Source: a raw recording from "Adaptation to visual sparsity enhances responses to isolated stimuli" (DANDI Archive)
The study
The authors image genetically targeted neurons in the optic lobe of living, head-fixed flies viewing light and dark patterns. They ask whether responses depend on stimulus sparsity, that is, whether contrast changes are rare and isolated or dense. The optic lobe has repeating columns; neighbouring columns serve neighbouring points of the visual field.

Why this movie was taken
It is one of many recordings from several cell types in the ON (brightening) and OFF (darkening) pathways. Here Mi1, ON-pathway medulla cells, express GCaMP6f (UASGC6f; R19F01; brighter = more calcium) in a female aged 2-7 days. One optical plane. Top: fluorescence. Bottom: change from each pixel's median in the clip (grey none, white brighter, black dimmer). First minute (0-59.69 s) of 7 min; 195 frames, each averaging 4 raw frames, about 0.31 s apart at the stated 13 frames/s (the file also gives a conflicting 3). Background subtracted and smoothed; fixed contrast. Stimulus identity and times, and scale, are not recorded. Speckle is photon noise; paired black and white edges may be tissue motion; faint stripes may be stray stimulus light. The view may be rotated or mirrored.

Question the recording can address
Does Mi1 calcium change during this minute, and if so where, when and in what pattern?

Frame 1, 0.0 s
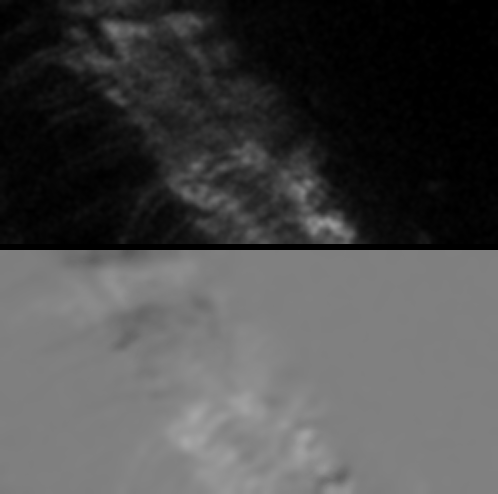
Mi1 neurons repeat once per column through the medulla, so the population forms a map of visual space. In other work, L1, driven by photoreceptors, releases glutamate that inhibits Mi1. Brightening reduces that release, so Mi1 depolarises, calcium enters and GCaMP6f brightens; removing the glutamate-gated chloride channel GluClα from Mi1 alone spares this response, so parallel inhibitory routes contribute (PMC6845231). Mi1 arborises mainly in layers M1, M5 and M9-10, and in M10 it supplies T4, the first direction-selective ON cells. The experiment asks whether these columnar signals depend on how rare or dense contrast changes are; this clip can show only where and when Mi1 calcium varies.

Here many Mi1 arbors merge into an oblique band of neuropil, with brighter patches along both margins at one end and a dimmer interior, perhaps arbor layers separated by thinner neurites. Faint curved strands leave one flank and are probably neurites. Resting fluorescence also reflects expression and how much arbor lies in the plane, so bright patches are not necessarily the most active.

The population begins unevenly: arbors in the brighter end sit above their clip median, while a patch toward the other end sits below it. That could be regional calcium elevation, perhaps already stimulus-driven, or early brightness before bleaching. The dark edges at the ends of the band may instead be slight tissue displacement.

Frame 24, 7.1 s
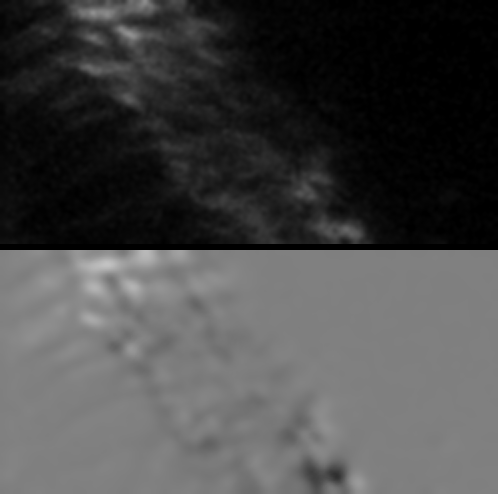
The Mi1 population fires two brief calcium rises across nearly the whole visible map, and a third begins in one part of it. At 0.3 s arbors everywhere brighten, most in the half that began bright, then fall below their median by about 1.5 s and stay there. At 4.3 s, one frame after this quiet level, arbors and flanking neurites rise together along nearly the whole band; they hold at 4.6 s and are mostly dim again by 5.2 s. Neither rise crosses the map in a clear order, so the columns probably share a drive such as brightening over a wide area. The rise follows the arbors and neurites while tissue beyond the medulla stays dark, which fits calcium entry and clearance better than stray light, and the recovery makes bleaching an unlikely main cause of the early fade.

At 7.1 s only the end that began dimmer is strongly bright, together with its neurites. Different columns are therefore now probably driven at different times, as expected if brightening reached one part of the visual field first, though spontaneous activity cannot be excluded. The whole band lurches sideways in this frame, leaving paired dark and bright edges at the opposite end, so its dimming is not clear evidence of inhibition.

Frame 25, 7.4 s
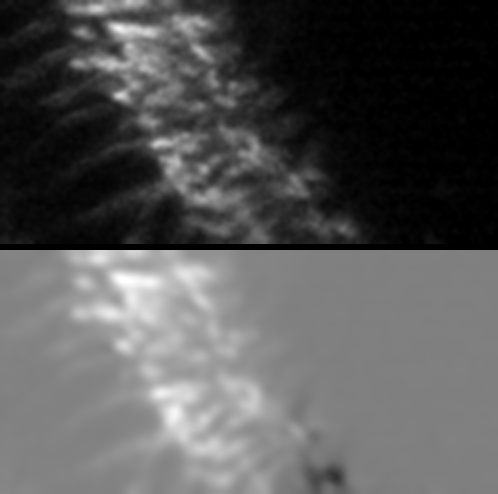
The calcium rise that began at the neurite-rich end of the Mi1 map has now run through most of it, within about 0.3 s, and stops just short of the far tip. Arbors along both margins and in the interior go from dim to well above their median, as do several flanking neurites, while the tip stays below its median. Signal across the depth of the band fits depolarisation spreading through whole Mi1 cells, and the rise is within GCaMP6f's speed.

The regional signal at 7.1 s was therefore probably the leading edge of this event rather than a separate local response. Two frames that add the map in order, neurite-rich end first and tip not yet, suggest a front crossing the columns more than a simultaneous response like that at 4.3 s. A bright edge or patch moving across the visual field would do this by releasing columns from L1's inhibition in turn; uneven onset of a shared drive, or a spontaneous wave, remains possible.

The arbors also shift and sharpen, so tissue movement contributes, but the broad gain, mostly without paired dark edges, favours calcium. The tip's low level need not be inhibition.

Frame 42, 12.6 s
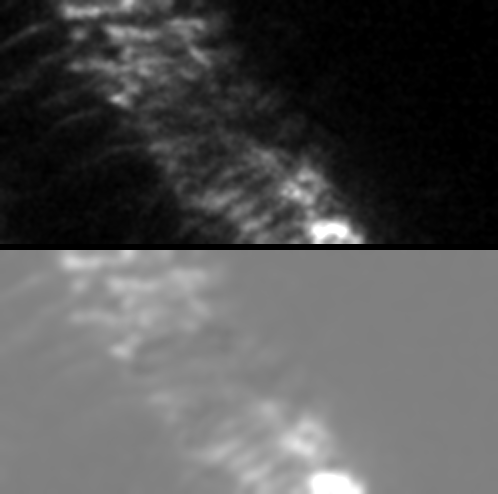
The Mi1 front reaches the far tip and leaves the map, and the population then settles into a raised calcium state that lasts to the end of this interval. At 7.7 s calcium at the neurite-rich end has already fallen, while the far half is at its peak and the tip has surged last. The whole crossing, from the neurite-rich end to the tip, takes about 0.6 s, which fits a feature moving across visual space better than one shared event.

By 8.3 s the transient has mostly gone. From 8.6 s calcium climbs again without any front, in the far half, at the neurite-rich end and in their neurites, and by 10 s the arbors average more than three times their 2 to 4 s level. Columns between stay only modestly raised. The level then falls by about a third by 12 s but remains high. The tissue lurches sideways at 8.6 to 8.9 s, so a change of focal plane may add to this rise, yet the arbors keep the same texture and the gain follows particular groups of columns. Sustained visual drive, or a change in the fly's state that raises excitability, could cause it; nothing here tells them apart.

The tip climbs stepwise from 8.3 s, levels off, and jumps to its highest level at 12.6 s, while its neighbours do not, so a new local input may be starting there.

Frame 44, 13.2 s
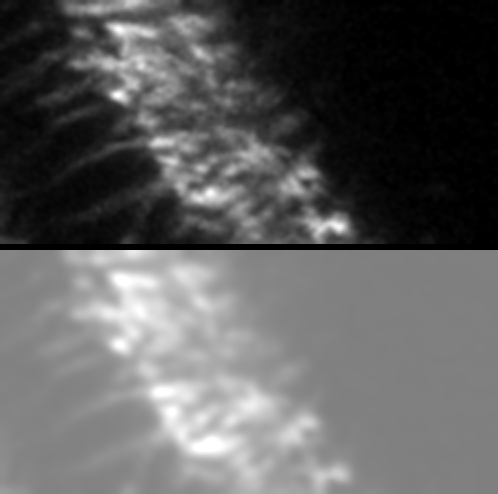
Mi1 activity now travels along the retinotopic map, one group of columns handing over to the next. At 12.6 s the far tip has jumped above its neighbours. By 12.9 s calcium has surged through the far half, across its whole depth, while the opposite end has not yet risen beyond its already raised level. By 13.2 s the tip and outer far half are falling, and the middle and neurite-rich end have surged. The flanking neurites brighten in the same order as the arbors beside them, which supports whole-cell depolarisation more than tissue movement, though the band also shifts slightly.

A bright edge or patch moving across the visual field would produce this order, each column being released from L1's inhibition in turn; a spontaneous wave is not excluded. The order is the reverse of that at 7.1 to 7.7 s, which ran from the neurite-rich end to the tip, so the feature would have crossed the same part of visual space in the opposite direction. The far tip's brightness at 12.6 s was probably the leading edge of this event, on top of the sustained level it already had.

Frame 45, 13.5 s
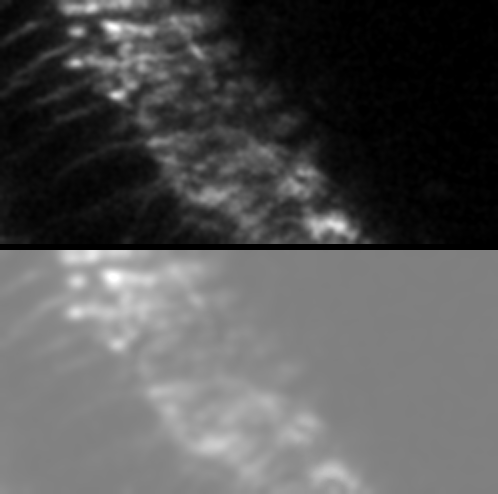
The Mi1 sweep leaves the map at the neurite-rich end. Within about 0.3 s the central columns fall by more than half across the depth of the band, and the arbors beyond them, toward the tip, lose much of their excess. The loss probably reflects a fading depolarising drive, with calcium extruded and buffered. It is fast for GCaMP6f, so tissue slipping out of the plane may add to it.

Small spots on the outer margin of the neurite-rich end stay bright or brighten, as do the outermost flanking neurites, while neurites beside the middle dim. These columns are the last that a front travelling from the tip would reach, so their lateness continues the handover seen from 12.6 to 13.2 s rather than contradicting it. The signal that remains in the far half and tip is about the level they held before the front arrived, so it is better read as the return of their earlier sustained calcium than as a second, simultaneous input.

Arbors shift and sharpen slightly, so the brightest spots may partly be tissue moving into focus.

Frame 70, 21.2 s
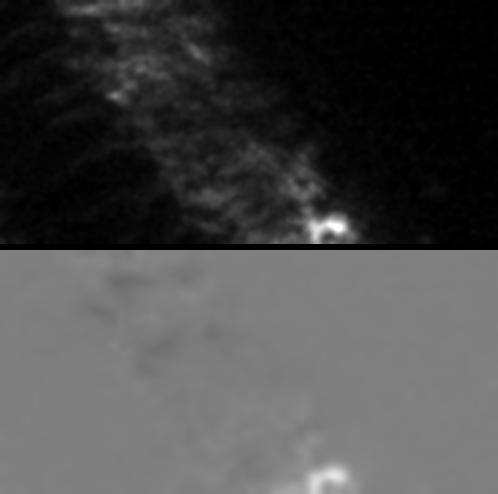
Mi1 columns keep calcium high in separate regions for several seconds, then one more front crosses the map and the raised state ends. The far half, in a block spanning both margins, holds the strongest calcium at 14.8 to 17.2 s. The neurite-rich end, weak at first, recovers by 17.2 s, and both regions weaken by 18.8 to 19.1 s.

Calcium then surges at the neurite-rich end at 19.7 s, spreads into the far half at 20.0 s, and peaks at the tip at 20.3 s as the first columns fall. This is the same order as at 7.1 to 7.7 s, though the added signal is smaller because it rides on a raised level. A third ordered crossing, about 6 to 7 s after the last, makes a repeated visual feature more likely than chance regional activity.

By 20.9 s nearly all arbors and neurites have dropped to or slightly below their median. The fall also starts at the neurite-rich end, without any large displacement of the tissue, so it looks like loss of calcium rather than of focus: the sustained drive, or the state that supported it, has ended. The tip alone stays bright at 21.2 s. Its later peak explains part of that delay; lasting local input, a calcium rise in a few stressed cells, or a shift of brighter tissue into the plane could explain the rest.

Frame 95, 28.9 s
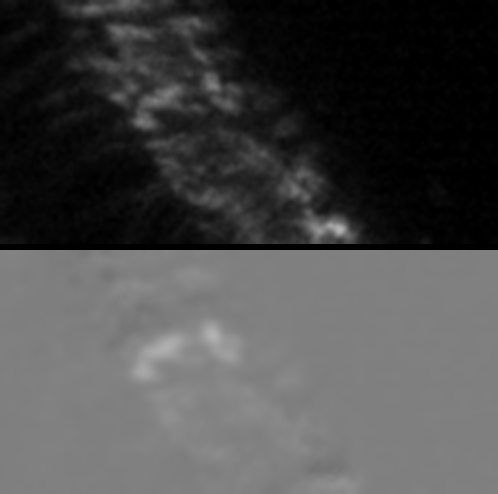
Mi1 activity passes through three stages: a local response, another front across the map, and a second, sharper local response. From 23.1 to 25.2 s a few columns just beyond the middle, toward the far half, brighten while their neighbours barely change; the signal is strongest on the neurite-bearing margin.

At 25.2 s calcium rises at the tip, at 25.5 s through the far half, and at 25.8 s at the neurite-rich end, where it lingers at 26.2 s after the rest has faded. This is the same order as at 12.6 to 13.5 s but weaker, as expected if a feature crossed in that direction with less effective contrast for Mi1. By 26.8 s nearly all arbors lie below their median, probably because drive has ended or because darkening has increased inhibition from L1; slight displacement may contribute.

At 27.7 s arbors brighten near the middle, on both margins of the band at about the same level along it. They roughly double at 28.0 s and remain raised at 28.9 s while columns on either side change little. Distal and proximal arbors of the same few Mi1 cells would give this pairing, so this is the clearest candidate for a local response, probably to brightening in a small part of visual space, although spontaneous activity remains possible.

The tip peaks as the front passes and then drops towards its median, so the lasting calcium rise I suggested at 21.2 s is less likely.

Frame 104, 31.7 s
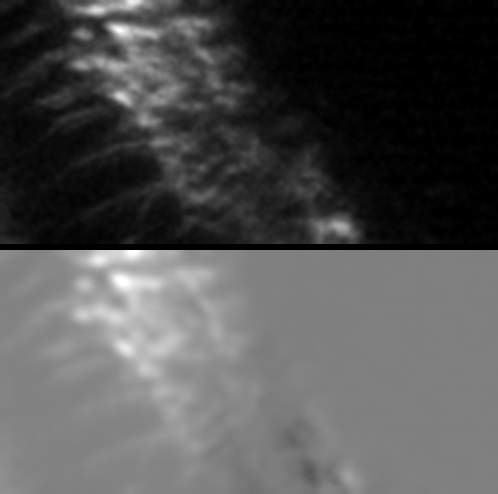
A large group of Mi1 columns switches on almost together after a quiet spell. First, the local response near the middle weakens on both margins at once, to about half by 29.8 s, holds at that level until 31.1 s and is nearly gone by 31.4 s. It has thus lasted more than 3 s, far longer than the passage of a front, so its drive probably persists in one place. The matched time course on the two margins supports distal and proximal arbors of the same few cells.

At 31.4 s arbors at the neurite-rich end sit at or slightly below their median. By 31.7 s they have surged in both margins and the interior, with the flanking neurites. The rise reaches the middle, and the far half stays near its median. Calcium entry through whole, depolarised Mi1 cells fits this depth, probably from brightening in one region of visual space, though spontaneous activity remains possible. As at 7.1 and 19.7 s, and unlike at 12.9 and 25.2 s, the neurite-rich end leads; whether activity will spread is unknown.

Paired dark and bright edges near the far tip show displacement, so its dimming is not evidence of inhibition; movement may sharpen the neurites but hardly explains so broad a gain.

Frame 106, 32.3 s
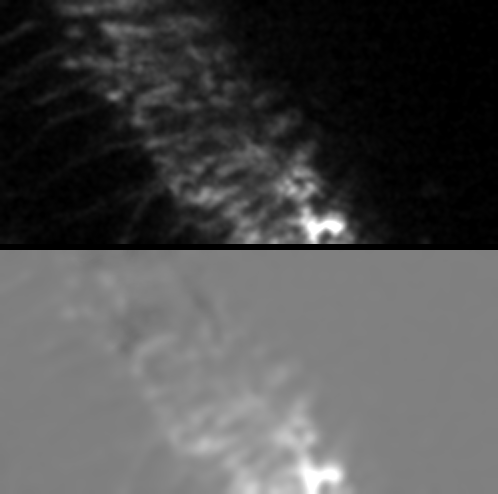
Mi1 activity is handed along the retinotopic map again, from the neurite-rich end toward the far tip, so the 31.7 s surge did spread. By 32.0 s calcium at the neurite-rich end is already falling, while the far half has surged across its depth, together with a curved neurite beside it. By 32.3 s the neurite-rich end is near its median, the far half is waning, and the tip peaks last.

This order, crossing the visible map in about 0.6 s, repeats that at 7.1 to 7.7 s and 19.7 to 20.3 s and is the reverse of that at 12.6 to 13.5 s and 25.2 to 25.8 s. Fronts have now alternated in direction five times, at intervals of roughly 6 s, which bright features crossing visual space back and forth would explain; spontaneous waves would hardly keep such regular turns. In other work individual Mi1 cells are not direction-selective, so direction here would lie in the order of columns, which T4 can read.

The band shifts slightly by 32.3 s, so displacement may exaggerate the rapid fall and the tip's brightness.

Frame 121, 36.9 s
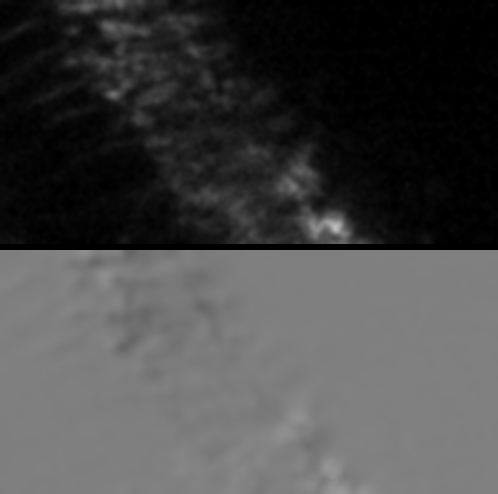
The Mi1 population falls quiet after the sweep, interrupted by one weak, patchy calcium rise. By 33.2 s the far half is back near its median and the tip just below it, so the strong drive has ended and calcium has largely been cleared in under 1 s. Arbors near the middle stay raised in a narrow strip across the band, brightest at both margins, probably distal and proximal arbors of a few columns. Their neighbours toward the neurite-rich end are below median.

At 34.5 s calcium rises modestly in two separate groups, one around the middle and neurite-rich end, the other in the far half on both margins, while the tip stays low. Separate inputs fit better than another sweep, though softer focus may contribute. Both groups subside by 35.4 s.

The dim arbors at 35.4 to 36.3 s may be inhibited by L1, but a median that includes active periods lies above rest, so they may simply be quiet. At 36.9 s the tip's slight rise accompanies tissue displacement and is not secure.

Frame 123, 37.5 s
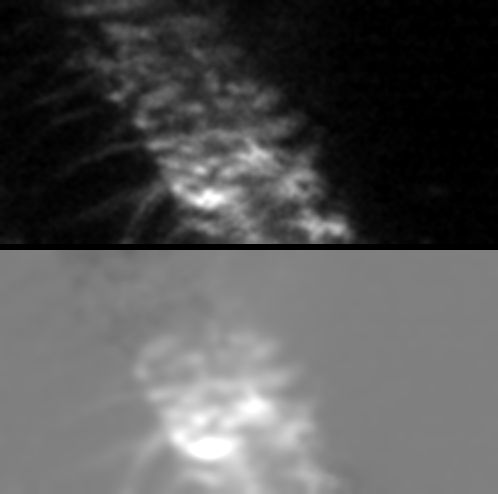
Mi1 activity is sweeping along the map again, now from the far tip toward the neurite-rich end, the same direction as at 12.6 to 13.2 s and opposite to 31.7 to 32.3 s. By 37.2 s calcium has surged at the tip and in the nearby far half, on both margins, while the middle stays quiet. By 37.5 s the tip has lost most of its excess, and the strongest signal has moved to columns nearer the middle, with a weaker front beyond them. Neurites beside these columns brighten with them, including the curved one, which supports depolarisation of whole cells.

A bright feature crossing visual space would release successive columns from L1's inhibition in this order, though a spontaneous wave remains possible. The neurite-rich end is still near or slightly below its median, so the sweep is incomplete. The tip's faint rise at 36.9 s, which I called insecure, was probably partly the onset of this event. Arbors shift slightly, but displacement cannot readily explain this ordered advance.

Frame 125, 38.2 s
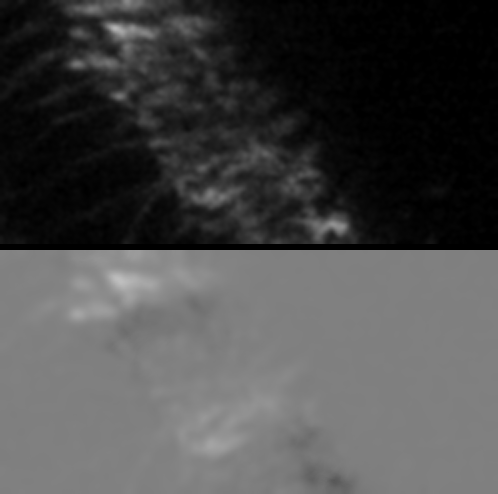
The Mi1 sweep reaches the neurite-rich end and dies away, completing the far-to-near handover that began at 37.2 s. By 37.8 s calcium has surged in that end's arbors, most strongly on the neurite-bearing margin, and its neurites brighten too, while the far half has lost most of its excess. By 38.2 s this last group is also fading, as expected if each column's depolarisation is brief and calcium is then cleared.

The crossing takes about 0.6 s, like the opposite sweep at 31.7 to 32.3 s, within the coarse frame interval. Similar timing in both directions fits bright features crossing visual space at similar speeds, although spontaneous waves are not excluded. Columns in the middle never become strongly bright, so their peak may fall between frames or their drive may be weaker.

The dim tip and the columns beside the active end need not be inhibited: the tip's median includes its long active period, and slight movement may contribute.

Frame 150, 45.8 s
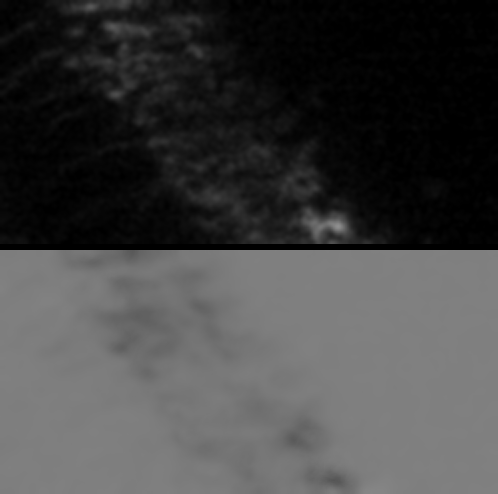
The Mi1 map alternates between quiet spells, a local response and a weak front, then falls to an unusually low level. After the sweep, most arbors are near their median by 39.4 s. From 40.9 to 41.8 s calcium is modestly raised in a few columns between the middle and the neurite-rich end, and in nearby neurites, while their neighbours change little. As at 27.7 s, this fits a few cells driven together, though the signal is much weaker. The far tip brightens too, where displacement is an equally good explanation.

Calcium then crosses the map in order. The outermost neurites and spots at the neurite-rich end brighten at 44.0 s, that whole end at 44.3 s, the far half at 44.6 s and the tip at 44.9 s, by which time the leading end is below its median. The order is the same as at 19.7 to 20.3 s and 31.7 to 32.3 s. It is weaker than the latter, which suggests a feature less effective for these ON cells, perhaps of lower contrast.

By 45.2 to 45.8 s nearly all arbors are well below their median, on average to little more than half of it. The loss is too quick for bleaching and lacks bright partner edges, so calcium has probably fallen, either because drive ended or because darkening increased inhibition from L1. Movement out of the plane could add to it.

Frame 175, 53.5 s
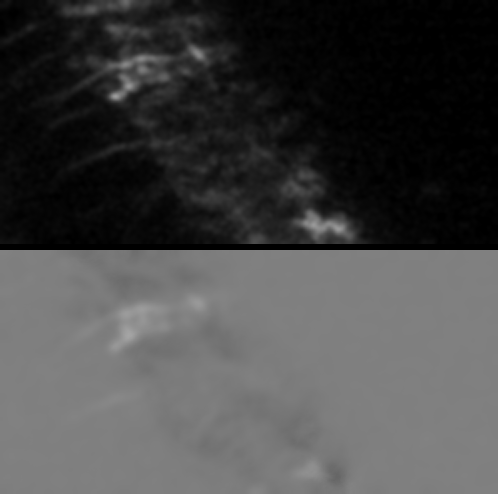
Mi1 activity again crosses the map in order and falls away, and then a few columns become weakly active while their neighbours stay quiet. Before this, the region between the middle and the neurite-rich end is faintly raised from 47.1 s and clearly so, as a narrow strip across the band, at 49.5 s. At 49.8 s calcium surges in the far half and tip. At 50.2 s it has left the tip and reached the neurite-rich end, and at 50.5 s only that end and its outermost neurites remain bright. This repeats the order at 25.2 to 26.2 s and 37.2 to 37.8 s, at an amplitude nearer the first, and nearly all arbors lie below their median by 51.1 s.

From 52.6 s, and most clearly at 53.5 s, calcium is raised in a narrow strip crossing the band, from a bright neurite through the adjoining arbors to a spot on the opposite margin, while columns on both sides are slightly below median. The gain is well below that at 28.0 s, but the outline is as sharp, and its continuity supports whole-cell depolarisation. Mi1 cells are intrinsic to the medulla, so the outside neurites are probably cell-body fibres, making their margin the distal one and the opposite spot probably M9-10 arbor.

Brightening in a small part of visual space is likely, though spontaneous activity remains possible. Sharper focus may exaggerate the contrast, and could explain another neurite that brightens without its adjacent arbors. The tip's paired edges indicate displacement.

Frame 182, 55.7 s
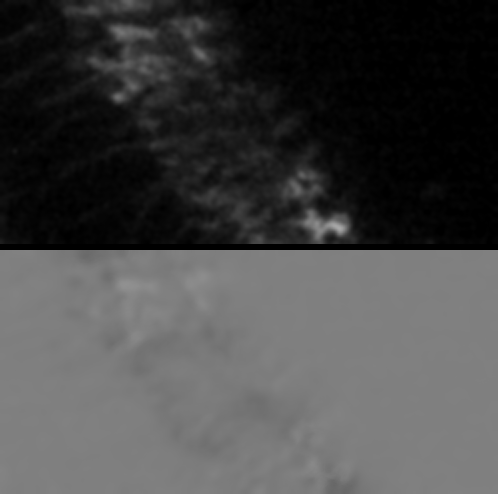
The local Mi1 response fades quickly and returns once, weakly, while the rest of the map stays quiet. The same few columns remain raised at 53.8 s, weaken at 54.2 s and sit near their median at 54.5 to 54.8 s, as expected if depolarising drive ends and calcium is cleared, although the band is displaced in those two frames. They are raised again at 55.1 to 55.4 s and have lost that excess by 55.7 s, in the distal arbors and the bright neurite alike. The return comes partly with crisper arbors, so focus may account for some of it, but a second brief input to the same columns is possible.

At 55.7 s a weaker excess lies in adjacent columns toward the neurite-rich end, on both margins. That pairing fits a few neighbouring Mi1 cells becoming active, perhaps because a bright feature moved slightly, but one frame with a small tissue shift cannot establish a handover.

Columns from the middle into the far half stay slightly below median, probably at rest rather than inhibited. The tip's bright spot fades while a dark partner edge persists, so displacement remains the likelier explanation there.

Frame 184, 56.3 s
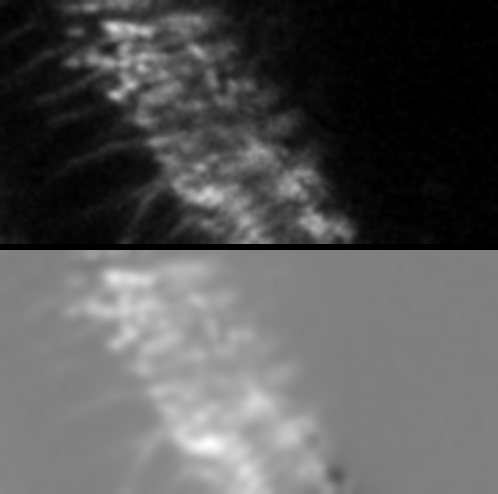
Mi1 activity sweeps along the retinotopic map again, starting at the neurite-rich end as at 31.7 to 32.3 s. By 56.0 s calcium has surged there on both margins and in the interior, together with the flanking neurites, while the far half stays at or slightly below its median. By 56.3 s the far half has surged across its depth and the curved neurites beside it have brightened, while the outermost neurites at the leading end have dimmed.

Fronts in this order have come at about 7.4, 19.9, 31.9 and 44.4 s, each time alternating with the reverse order, so a repeated visual feature crossing the field is much more likely than spontaneous waves. The recruitment is strong, as at 31.7 s and unlike the weak front at 44.3 s. The leading end has faded only partly, so successive columns overlap, as expected if calcium and GCaMP6f outlast the drive. The middle now rises about as much as the leading end, and less than the far half.

The weak excess at 55.7 s was probably this sweep's onset rather than a separate local response. Arbors shift and sharpen by 56.3 s, which may exaggerate the gain, and the tip's dark spot still looks like displacement.

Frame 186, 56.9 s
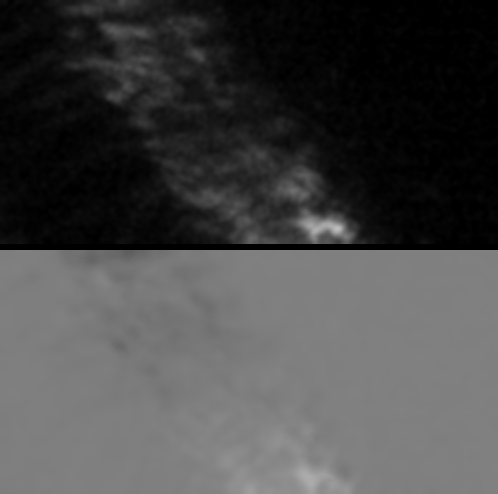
The Mi1 sweep reaches the far tip and dies out, completing the same order as at 31.7 to 32.3 s. By 56.6 s calcium at the neurite-rich end and middle has fallen almost to its median, the far half is waning, and the tip surges to the strongest signal of this sweep. By 56.9 s the tip keeps only a modest excess and the flanking neurites have faded, as expected if depolarising drive has passed and calcium is being cleared.

The crossing again takes about 0.6 s from the leading end to the tip, so a visual feature repeating the same path is plausible, though spontaneous waves are not excluded. The visible tip is probably proximal arbor, its distal partners lying outside the field.

Slightly low arbors at the leading end may simply be at rest. Softer focus at 56.9 s may exaggerate the overall fall, but not the tip's delayed peak.

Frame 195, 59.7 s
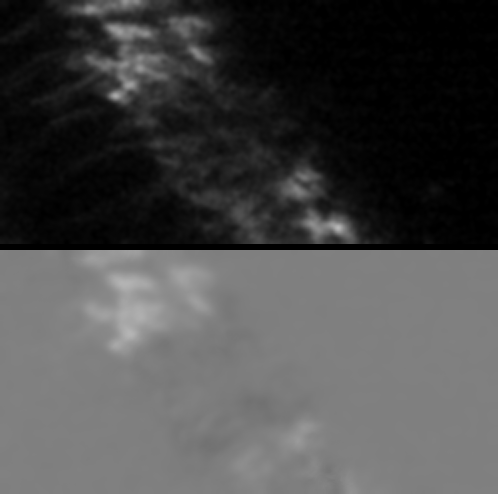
Mi1 columns at the neurite-rich end become active again after a short quiet spell, and this time the activity builds slowly instead of sweeping across the map. At 57.2 s nearly all arbors are at or slightly below their median. By 57.8 s calcium has risen in a few columns on both margins, which fits distal and proximal arbors of the same cells. It weakens at 58.8 s, strengthens at 59.1 s, and by 59.7 s includes adjacent columns toward the middle, with a clear boundary against quiet neighbours.

Two seconds of growth over a short distance, against about 0.6 s for a whole crossing, suggests a slowly moving or lingering bright feature, or repeated local drive; spontaneous activity remains possible. A weaker paired rise in the far half at 59.7 s suggests a second input, while the tip's paired edges still indicate displacement.

Over this minute Mi1 calcium thus shows both ordered sweeps and local responses, but without stimulus times neither can be tied to sparsity or adaptation.

